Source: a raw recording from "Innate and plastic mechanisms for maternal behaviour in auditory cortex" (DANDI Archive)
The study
Mouse pups away from the nest emit ultrasonic distress calls, and virgin females can learn to retrieve them while co-housed with a mother and litter. The authors imaged calcium in excitatory or inhibitory neurons of female auditory cortex during tones, pup calls and tempo-morphed calls, asking how much call sensitivity is innate and how experience and oxytocin shape it.

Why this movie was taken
It is one of many recordings made across mice, sounds and stages, before co-housing and after retrieval began. Mouse NV63 (C57BL/6), a virgin female co-housed during playback of slowed calls, was imaged in vivo 24 h after first retrieving pups. Calls with changed inter-syllable intervals were played; sound times are not stored. One grey two-photon panel shows excitatory neurons with a calcium indicator (type not recorded); a cell brightens as calcium rises with firing. The clip is an unselected excerpt, raw frames 776-1009 of 1220, 58.62 s at about 3.9 frames/s. A 5-frame (1.3 s) running mean and 1.1 px smoothing blur brief events; flickering grain is photon noise. Contrast is fixed; motion and bleaching are uncorrected. Scale is unknown, and the picture may be rotated or mirrored.

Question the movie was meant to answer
Do excitatory neurons in this field change brightness while morphed calls are played, and if so which cells, when and for how long?

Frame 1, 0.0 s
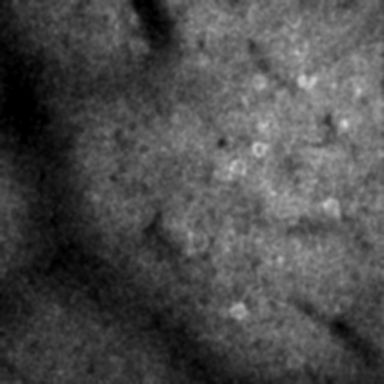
Excitatory neurons of the auditory cortex, mostly pyramidal cells, receive sound-driven input from thalamus and from one another, while local inhibitory cells limit how long they fire. Each burst of spikes opens voltage-gated calcium channels, and the indicator reports the calcium that enters; in other preparations it rises quickly and is cleared over roughly a second. This female retrieved pups for the first time a day earlier, after co-housing with slowed calls, so the recording asks whether these cells respond to calls with altered syllable timing.

At this moment about a dozen cell bodies stand out from a diffuse glow of neuropil, the mesh of labelled dendrites and axons. Several are rings, because the indicator fills the cytoplasm but is largely kept out of the nucleus. A more evenly filled cell near the lower vessel seems to send a thin process, probably a dendrite, away from its soma. Blood vessels carry no indicator and absorb light, so they leave dark bands and probably shade the tissue beneath.

One frame cannot separate firing from strong indicator expression: the bright somata may be active or simply well labelled, and many dim, silent neurons may lie hidden in the neuropil. This is the baseline for judging later changes.

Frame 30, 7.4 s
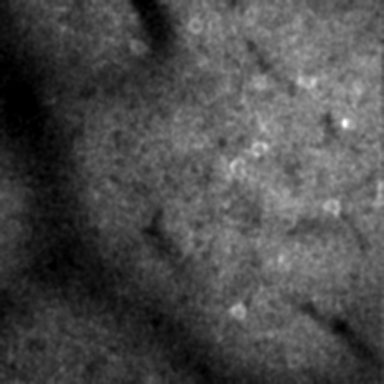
A few excitatory neurons change their calcium while most labelled neighbours stay steady, so activity here looks sparse rather than field-wide. The longest change is in a compact bright body beside the short upper-right vessel branch: it dims to about half its starting contrast by 2.6 s, brightens by 4.9 s and is still bright at 7.4 s. Repeated spiking probably lets calcium enter faster than pumps clear it. Its small, filled profile could be the edge of a soma or a dendrite cut across.

Two briefer transients follow. A soma at the right edge switches on at about 5.6 s, peaks near 6.7 s and has lost half its rise by 7.4 s. A small body between the triangular soma and the right-hand vessel is bright from about 6.1 to 7.2 s. Fast rise and fall while neighbours hold steady fits short bursts of spikes followed by calcium clearance. A ring-shaped soma beside the broad upper vessel is just becoming visible at 7.4 s.

Slight depth movement may contribute, since a thin vessel segment sharpens beside the ring soma at the right-hand vessel. The bright ring cells change little, so their brightness is probably mostly baseline labelling. The process I called a dendrite is no longer clear, which weakens that reading. Without sound times, none of this can be tied to a call.

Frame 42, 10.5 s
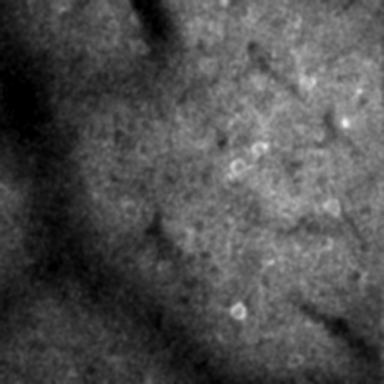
Several excitatory neurons go through brief calcium transients, while others nearby hold steady. The soma beside the broad upper vessel, a faint ring at 7.4 s, fills and brightens by 7.9 s, peaks around 8.4-9.0 s and has sunk into the neuropil by 10.5 s. Its neighbours and the adjacent vessel change far less, so a burst of spikes followed by calcium clearance explains this better than depth movement. A ring soma beside the large vessel and a small body next to it rise and fall over nearly the same period, both peaking near 9.0 s. A bright process at the upper edge lights up from about 9.0 to 10.0 s. Shared input could explain this clustering, though chance overlap is possible and smoothing hides the exact order.

The compact body beside the short vessel branch stays bright for longer, probably through continued firing or slower calcium clearance. The soma at the right edge has a second, smaller peak near 8.7 s and fades after about 9.5 s. By 10.5 s the triangular soma has become a brighter ring, possibly starting its own response; faint strands nearby may be dendrites, but a small focal shift could contribute.

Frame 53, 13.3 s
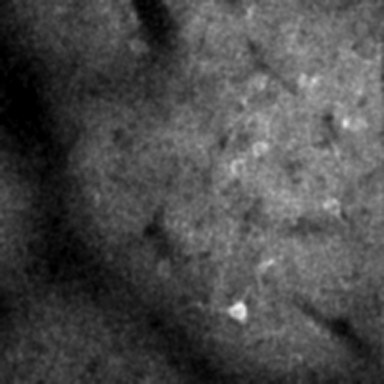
The triangular neuron and the elongated structure above it take in calcium together, then part company. Both begin to rise at about 10.5 s and reach a first peak near 11.3-11.5 s, with a thin branching process lit beneath the elongated structure, and both drop by 12.0 s. The elongated structure, probably a dendrite or the edge of a soma, keeps fading and has lost about half its rise by 13.3 s. The triangular neuron instead climbs again from 12.3 s, jumps after 13.1 s and is brightest at 13.3 s, its dim centre now filled. A second burst of spikes probably adds calcium faster than the cell clears it.

A rounded cell beside the compact bright body switches on at about 11.5-11.8 s, stays bright through 12.8 s and is falling by 13.3 s.

Thin processes radiate from the triangular soma, supporting my first dendrite reading. One seems to run into the branching process below the elongated structure. The shared onset fits one cell or common input; the later split favours two cells whose branches overlap. A slight focal shift may help, as a thin vessel also changes outline. The brief spot at 11.8-12.8 s could be a one-frame artefact stretched by averaging.

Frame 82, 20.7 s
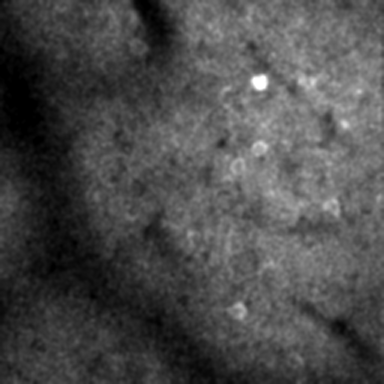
The soma beside the thin upper vessel starts the strongest calcium response yet seen in that part of the field: a faint ring through 19.5 s, it is a filled, display-saturating disc by 20.7 s. It lies well away from the cell beside the broad upper vessel that fired near 8.4-9.0 s, so this is a different neuron, previously quiet. Neighbouring somata barely change, so this is a local response rather than a focal shift.

The triangular neuron kept rising past 13.3 s and peaks near 14.3 s, where part of its soma saturates the display. It drops clearly by 15.9 s and returns to a ring, as expected when firing slows and calcium is cleared. As it declines, the elongated structure above brightens again, peaking near 16.9 s and losing about half of that by 19.5 s. This repeat, out of step with the triangular cell, strengthens the case for separate neurons.

Thin processes on either side of the short vessel branch light up together from about 13.6 to 15 s, probably as calcium rises in dendrites of one neuron whose soma lies outside the plane. The compact body nearly disappears at 15.9 s and returns by 18.2 s. The adjacent vessel also changes outline, so depth movement may contribute.

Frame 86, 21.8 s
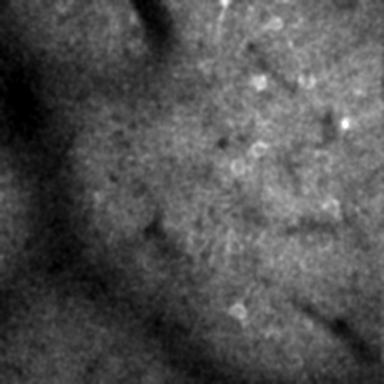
The strong burst in the soma beside the thin upper vessel is ending: the cell still saturates the display at 21.0 s, dims from 21.2 s and is a mottled, moderately bright body by 21.8 s. Firing has probably slowed or stopped, letting pumps and buffers lower its calcium. Saturation hides the true peak, and averaging blurs the decay rate. The two ring neurons below it hold steady, so calcium clearance explains most of the fall.

As this cell dims, three other sites brighten almost together from about 21.2-21.5 s: the compact body beside the short vessel branch, a bright process at the upper edge, and a soma nearby. The process also lit up near 9-10 s, again while the compact body was bright. Shared input or a common source cell could explain this, as could chance.

The thin upper vessel becomes a more continuous line, and the triangular neuron's side process gives way to one below its soma, so a slight depth change may add to what comes into view. But the ring neurons and other vessels keep their contrast, which makes newly raised calcium the likelier explanation for the bright new sites.

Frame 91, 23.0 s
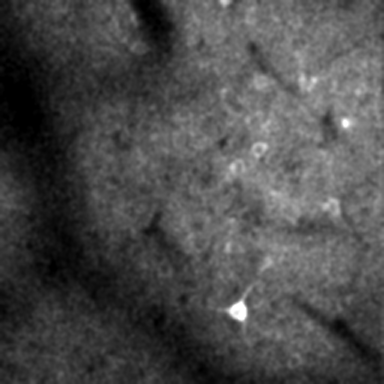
The triangular neuron fires its strongest burst so far. Its soma brightens slightly up to 22.5 s, jumps at 22.8 s and nearly saturates the display by 23.0 s, leaving a small dim spot where the nucleus probably excludes indicator. Such a steep rise suggests closely spaced spikes, although averaging blurs the onset. Processes light up above, to the side and below, consistent with dendrites in which backpropagating spikes or synaptic input opened calcium channels.

The upper process points toward an elongated patch that brightens at the same time, with a dim gap between them. If this is the structure seen earlier, the shared timing weakens my case for separate cells: it could be a dendrite of this neuron that leaves the focal plane, or a co-active neighbour.

The soma beside the thin upper vessel keeps fading as calcium clears, while the compact body stays bright. The upper-edge soma and process both peak near 22.3 s, and by 23.0 s the soma has almost gone while the process is at about half. A rise and fall of this length, while ring cells and vessels hold their contrast, fits a brief shared transient better than defocus.

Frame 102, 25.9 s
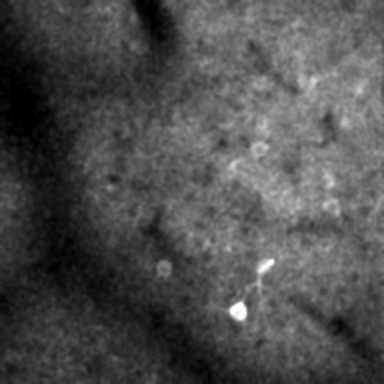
The triangular neuron's calcium sags and the elongated structure above it starts its strongest response so far. The triangular soma stays near or at display saturation throughout, but its saturated core is widest near 23.8 s and shrinks to a small patch by 25.6 s. Firing has probably slowed, though not stopped. The elongated structure is lost in the neuropil by about 24.3-24.8 s, reappears at 25.3 s and is intensely bright by 25.9 s, with a stalk that forks below it. This rise while the triangular soma declines again favours a separate neuron, with the stalk as its dendrite. But one fork bends toward the triangular cell, whose straight upper process has faded, so the two may share or merely cross a branch.

A small ring cell, apparently paired, brightens at 23.3-24.1 s, then fades, perhaps a weak transient. The compact body fades by 24.6 s, probably as its burst ends. The ring soma beside the large vessel brightens weakly near 24 s and strongly by 25.9 s, when its rim and centre both reach about twice their resting level. Its repeated transients make it an active neuron rather than one newly in focus.

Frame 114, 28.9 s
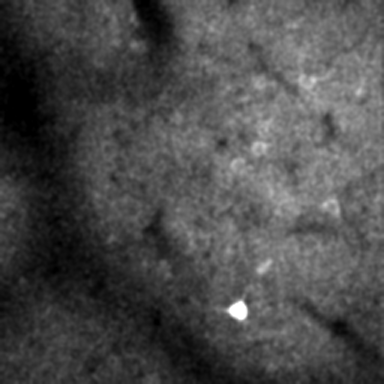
The triangular neuron fires a renewed burst and then starts to clear its calcium, while the elongated structure above it winds down. The triangular soma's dim centre disappears by 26.9 s, and its saturated core widens from 26.6 s to a maximum near 27.9 s, then shrinks through 28.9 s. Sustained spiking probably outpaced clearance until about 27.9 s. Its side and upper processes are brightest around 26.9-27.9 s, then thin out, in step with the soma, as expected when spikes invade the dendrites and then slow.

The elongated structure peaks near 26.4 s and fades over about 2.5 s, losing its forked stalk first. It was falling while the triangular soma was still rising, which fits a separate neuron whose burst has ended. However, the stalk and the triangular cell's upper process nearly meet at 26.9 s, so a shared dendrite remains possible.

The ring soma beside the large vessel peaked near 26 s with its centre filled and fades through 28.9 s, probably clearing calcium after a burst that overlapped the triangular cell's. Thin processes on both sides of the short vessel branch brighten together near 27.9 s, the same set that lit up near 14 s. Their repeat in the same pattern favours dendritic calcium in one neuron over tissue drifting through focus.

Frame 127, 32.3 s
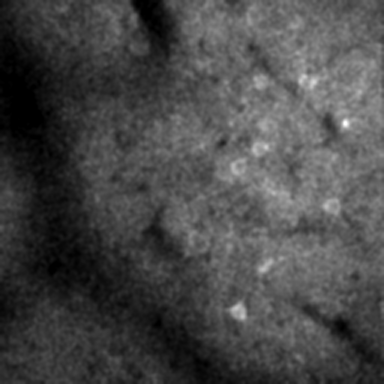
The triangular neuron's long burst is ending, and its calcium is now being cleared. Its soma still saturates the display at 29.4 s, but its saturated core has been shrinking since about 27.9 s; it narrows further at 29.9 s and is an evenly filled, moderately bright body by 32.3 s. Spiking has probably slowed or stopped, so pumps and buffers outpace entry. Its side and upper processes fade too.

As it declines, the elongated structure brightens again from 29.9 s, peaks near 30.2-31.0 s with its lower stalk faintly lit, and is dimmer by 32.3 s. This renewed opposite trend favours a separate neuron, though a shifting focal plane could mimic it.

The compact body beside the short vessel branch reappears faintly at 31.2 s and is a sharp bright spot by 32.3 s, probably another burst. The ring soma near the right-hand vessel changes outline without brightening much, so slight tissue movement may continue. Most other ring somata stay nearly steady, keeping activity sparse.

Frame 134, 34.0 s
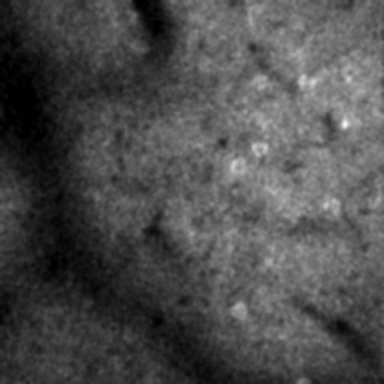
The active neurons by the lower vessel are returning toward rest. The triangular soma keeps dimming and is a modest, rounder body without clear processes by 34.0 s, close to its level before the burst; calcium clearance after firing explains this, though its changed outline leaves room for slight movement. The elongated structure fades by about 33.3 s, leaving only a small patch, so the two no longer show opposite trends.

The compact body beside the short vessel branch stays near saturation, dimming only slightly at 34.0 s, so renewed spiking probably sustains its calcium.

The lower of the two central ring neurons brightens abruptly around its rim at 32.8 s, stays level to 33.8 s and weakens by 34.0 s. A small ring soma above the compact body appears over the same second. Both could be small transients in cells I had treated as steady, but the lower ring's abrupt start and flat top could also be a very short event stretched by averaging. A thin vessel segment emerges and the neighbouring ring changes shape from about 33.3 s, so slight depth movement may contribute, although most landmarks stay put.

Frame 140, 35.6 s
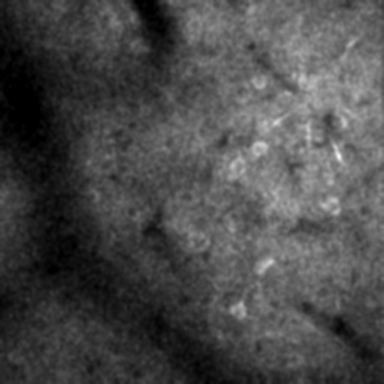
Several thin processes around the short vessel branch light up almost together, probably as calcium rises in the dendrites of one neuron. They appear faintly at 35.1 s and sharpen by 35.6 s, the brightest just below the vessel. Their lines roughly converge between that branch and the thin upper vessel, where no bright soma is visible, so the cell body could lie outside the focal plane. The same set lit up near 14 s and 27.9 s, each time for one to two seconds. This recurrence in one fixed pattern favours backpropagating spikes invading an arbor. The tissue begins to slide sideways by a small fraction of a soma's width as they brighten, so movement may still help bring some branches into view.

The compact body dims from about 35.1 s, and a short streak lies where it was by 35.6 s. This could be the same dendrite cut across, as I suggested early on, or a neighbouring process of this arbor.

The elongated structure brightens again from 34.3 s and peaks near 35.3 s, while the triangular soma stays at its resting level as a modest, angular ring. Firing without any rise in the triangular cell is strong support for a separate neuron.

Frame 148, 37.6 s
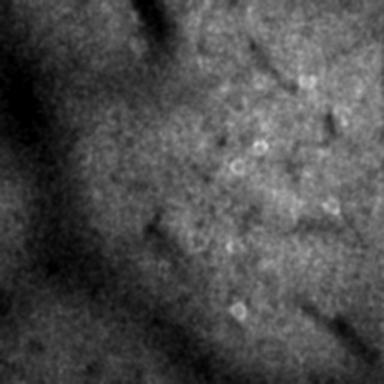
The activity around the short vessel branch and the elongated structure ends, and calcium falls toward rest. The dendrite-like processes stay bright to 35.8 s, weaken at 36.3 s and are almost gone by 36.9 s, together with the streak left beside the compact body. The elongated structure is largely lost between 35.8 and 36.3 s, much faster than its earlier 2.5 s fade. A shorter burst would leave less calcium to clear, but movement may help: the tissue slides sideways by a few hundredths of a soma's width between about 35 and 36 s. The central ring neurons and most vessels keep their contrast, so any depth change is slight and need not account for these losses.

The triangular soma is now a rounded ring with a dim centre, consistent with low calcium. The two central ring neurons show no burst. A soma near the right edge rises from about 35.6 s, peaks at 36.3-36.6 s and is gone by 37.4 s, a time course that fits a calcium transient. A small ring above the thin upper vessel also appears briefly near 36.1-36.6 s, as the soma beside that vessel becomes fainter. The paired ring cell seen near 24 s brightens weakly from 36.6 s.

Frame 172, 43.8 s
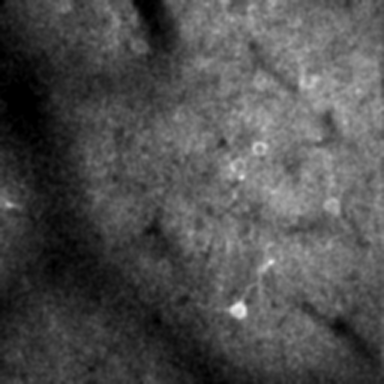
Several neurons fire in close succession after about three quieter seconds. A paired body between the central ring neurons and the triangular cell, perhaps two touching somata, rises slightly near 39.4 s, brightens by 40.7 s, saturates the display at 41.7 s and is fading by 42.7 s. The triangular neuron is still dim at 40.7 s, rises steeply by 41.7 s with its side and upper processes lit, peaks near 42.5 s and has begun to decline by 43.8 s. The ring soma beside the large vessel brightens and fills from 41 to 42.5 s, as it did during the triangular cell's previous long burst, and a soma near the upper edge peaks near 42.5 s. Shared input or connections could explain the overlap, as could chance.

The elongated structure brightens about a second after the triangular soma, from 42.8 s, and the upper process now appears to run from that soma into its forked stalk. This weakens my separate-neuron reading: the structure may be a dendrite of this cell, although crossing branches would look similar.

The paired body falls smoothly to its resting level by 43.8 s, as calcium clearance predicts. A new spot appears beside the lower central ring neuron.

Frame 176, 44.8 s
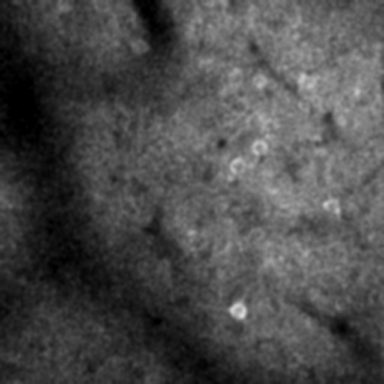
The triangular neuron is clearing calcium after its burst. Its soma dims gradually and by 44.8 s is a bright ring around a dimmer centre, as expected if spiking has slowed and pumps outpace entry. The paired body and the ring soma beside the large vessel are near rest, so the recent cluster of activity is over.

The elongated structure and its forked stalk fade much faster, weakening by 44.0 s and nearly gone by 44.3 s, compared with about 2.5 s for its earlier fade. Thin processes can clear calcium quickly, but slight movement may add to the loss. The spot beside the lower central ring neuron and a short process beyond the large vessel also fade. The soma by the right-hand vessel changes from a filled disc to an angular outline, and the thin vessel beside it blurs out, hinting at a small local shift. Elsewhere the vessels and ring cells keep their position and contrast, so a change of plane across the whole field is unlikely. Whether the structure belongs to the triangular neuron remains unresolved.

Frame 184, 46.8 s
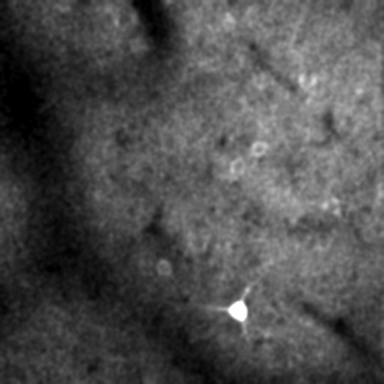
The triangular neuron fires another strong burst about five seconds after the last one began. Calcium clearance continues first: its soma dims to a moderately bright body by 46.1 s. The soma then saturates the display by 46.6 s, and its upper, side and lower processes light up with it. Closely spaced spikes probably drove this calcium entry, with backpropagation into the dendrites explaining the shared timing, although averaging hides their order. The processes emerge from a soma that itself brightens sharply, so focus alone cannot explain the change.

The ring soma beside the large vessel and the soma near the upper edge both brighten again at 46.6-46.8 s, as they did during the previous burst. This repeated overlap suggests that the three neurons share input or are connected, though a few events cannot exclude chance.

By 46.8 s the upper process can be followed farther as a faint, thin line, but the elongated structure does not light up. This again favours a separate neuron, unless the structure lies outside the current plane. The lower central ring weakens slightly, so a small focal change cannot be excluded.

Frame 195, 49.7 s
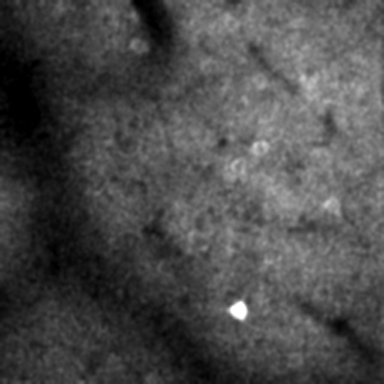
The triangular neuron reaches its peak and begins to clear its calcium, and its processes lose their signal first. Its side, upper and lower processes are strongest near 47.4 s, when the side process can be followed farthest toward the large vessel. They then shorten and dim, the lower one first, and almost none remain by 49.7 s. The soma still saturates the display, but its saturated core, widest from about 47.4 to 48.1 s, has shrunk to about half by 49.7 s, so its calcium is falling too. Spiking has probably slowed since about 48 s. In other cortical neurons calcium signals decay faster in dendrites than in somata (PMC6974354), which would explain why the processes fade earlier.

The ring soma beside the large vessel peaks near 47.4 s, its centre filled, and fades after 48.1 s; the soma near the upper edge brightens twice, near 47.1 and 48.7 s. Both overlap the triangular cell's burst again. Another ring beside the broad upper vessel becomes clearer, perhaps through a small focal change. The elongated structure shows at most a faint patch from 48.6 s, so it shows no strong response during this burst. That is compatible with a separate neuron, but also with a branch out of focus.

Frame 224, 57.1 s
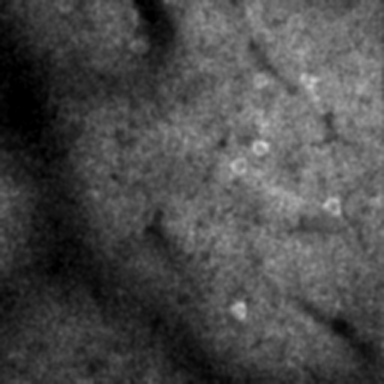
The triangular neuron ends its burst, clears most of its calcium, then fires again much more weakly. Its soma falls from display saturation at 49.7 s to a moderately bright body with a dimmer centre by 50.9 s, and is lowest around 52.5 s. This quick fall continues the decline already under way in its saturated core. The soma brightens again from about 53 s, with a step at 53.8 s, to a modest peak near 55.8 s, and has lost most of that rise by 57.1 s. Its processes stay unlit, so a few spikes probably added less calcium than earlier bursts did. Nearby ring somata change little, making a pure focus effect less likely, though small outline changes suggest slight movement.

A compact spot beside the short vessel branch is bright at 52.2 s, fading by 53.2 s and nearly gone by 54 s, probably a brief transient in the compact body. A small body at the edge of the large vessel brightens from 54.3 s, peaks near 55 s and fades, another weak transient. The elongated structure stays silent, so its relation to the triangular neuron remains unresolved. Activity is again sparse.

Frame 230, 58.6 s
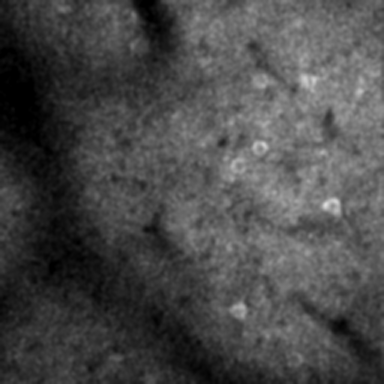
Most excitatory cells are near rest, but the soma by the right-hand vessel may be starting a small response. Its rim and its centre both brighten from about 57.6 s, and by 58.4 s the rim is brighter than at any earlier time in the excerpt. A few spikes would explain this rise, though without seeing it peak and fall I cannot exclude a small focal change. The triangular neuron finishes clearing the calcium from its weak response and is back near its resting level by 58.6 s, with no lit processes.

Some movement probably continues near 57.9 s: the short vessel branch changes shape and the lower central ring weakens. The small spot near the right edge is too faint to interpret.

Across the excerpt, the triangular neuron fired repeatedly for seconds at a time, and the ring soma beside the large vessel was active during its long bursts. Two different somata, one beside the broad upper vessel and one beside the thin upper vessel, each responded once and briefly, while the central rings showed no clear burst. Without sound times, these responses could be call-driven or spontaneous.

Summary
Excitatory auditory cortical neurons take in calcium when they spike, then clear it; the indicator reports that balance. Here, activity was sparse. The triangular neuron near the lower vessel dominated: it peaked near 14.3 s, fired strongly from 22.8 s, sagged near 25.6 s, surged again to about 27.9 s and had faded by 34.0 s. It burst again from about 41.7 s (peak 42.5 s) and from 46.3 s, clearing after about 48 s, then responded weakly near 55.8 s. Its processes lit up with several bursts, probably because backpropagating spikes or synaptic input opened dendritic calcium channels. A ring soma beside the large vessel brightened and filled during these long bursts, near 26, 42 and 47.4 s. Two different somata each responded once: one beside the broad upper vessel near 8.4–9.0 s, and one beside the thin upper vessel, more strongly, at 20.0–21.8 s. An elongated structure and a compact body brightened repeatedly, and a paired body peaked at 41.7 s. Converging processes around the short vessel branch lit up together near 14, 27.9 and 35.8 s, probably the dendrites of a cell outside the plane. The central ring neurons showed no clear burst. The tissue moved sideways by less than a tenth of a soma's width, and vessels and ring cells kept their contrast, so movement probably explains only minor changes.

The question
The movie answers this partly. Some excitatory neurons clearly change brightness. The triangular neuron stays bright for several seconds at a time: it is modest at 21.8 s, nearly saturated at 23.0 s, near or at saturation to about 29.9 s, lower at 32.3 s, saturated again near 42.5 s and from 46.3 to about 50 s, and at rest by 58.6 s. The soma beside the broad upper vessel and the one beside the thin upper vessel each respond for roughly one to two seconds, near 8.4–9.0 s and 20.0–21.8 s. The ring soma beside the large vessel has repeated transients of a few seconds. Most other labelled somata change little. Whether morphed calls caused any of this cannot be answered, because sound times are missing. Averaging blurs onsets, saturation hides peaks, and slight movement makes the smallest changes uncertain.

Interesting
1. The triangular neuron returns repeatedly to high calcium for seconds, and the ring soma beside the large vessel joins its long bursts. This could reflect shared input, summed responses to call trains, or persistent firing. I am confident of the repeats and overlap, unsure of the cause. Recovered sound times and targeted electrical recording would separate these.

2. The elongated structure starts with the triangular soma at 10.5 s and 22.8 s and seems joined to it at 43.8 s, yet it fires while that soma is at rest near 35.3 s and stays nearly silent in the burst from 46.3 s. In layer 5 cells of mouse visual cortex, only about 1.4% of tuft calcium events lacked a somatic event (PMC6974354), so a separate, overlapping neuron seems likelier. My confidence is moderate. A depth stack and simultaneous multi-plane imaging would trace the connection.

3. The triangular neuron's processes fade from 47.4 to 49.7 s, ahead of its soma, whose saturated core shrinks by about half. Dendrites may clear calcium faster, or spikes may invade them less over time. My confidence is low, given saturation. Fast, unsaturated soma–dendrite imaging with an inert reference dye would test it.

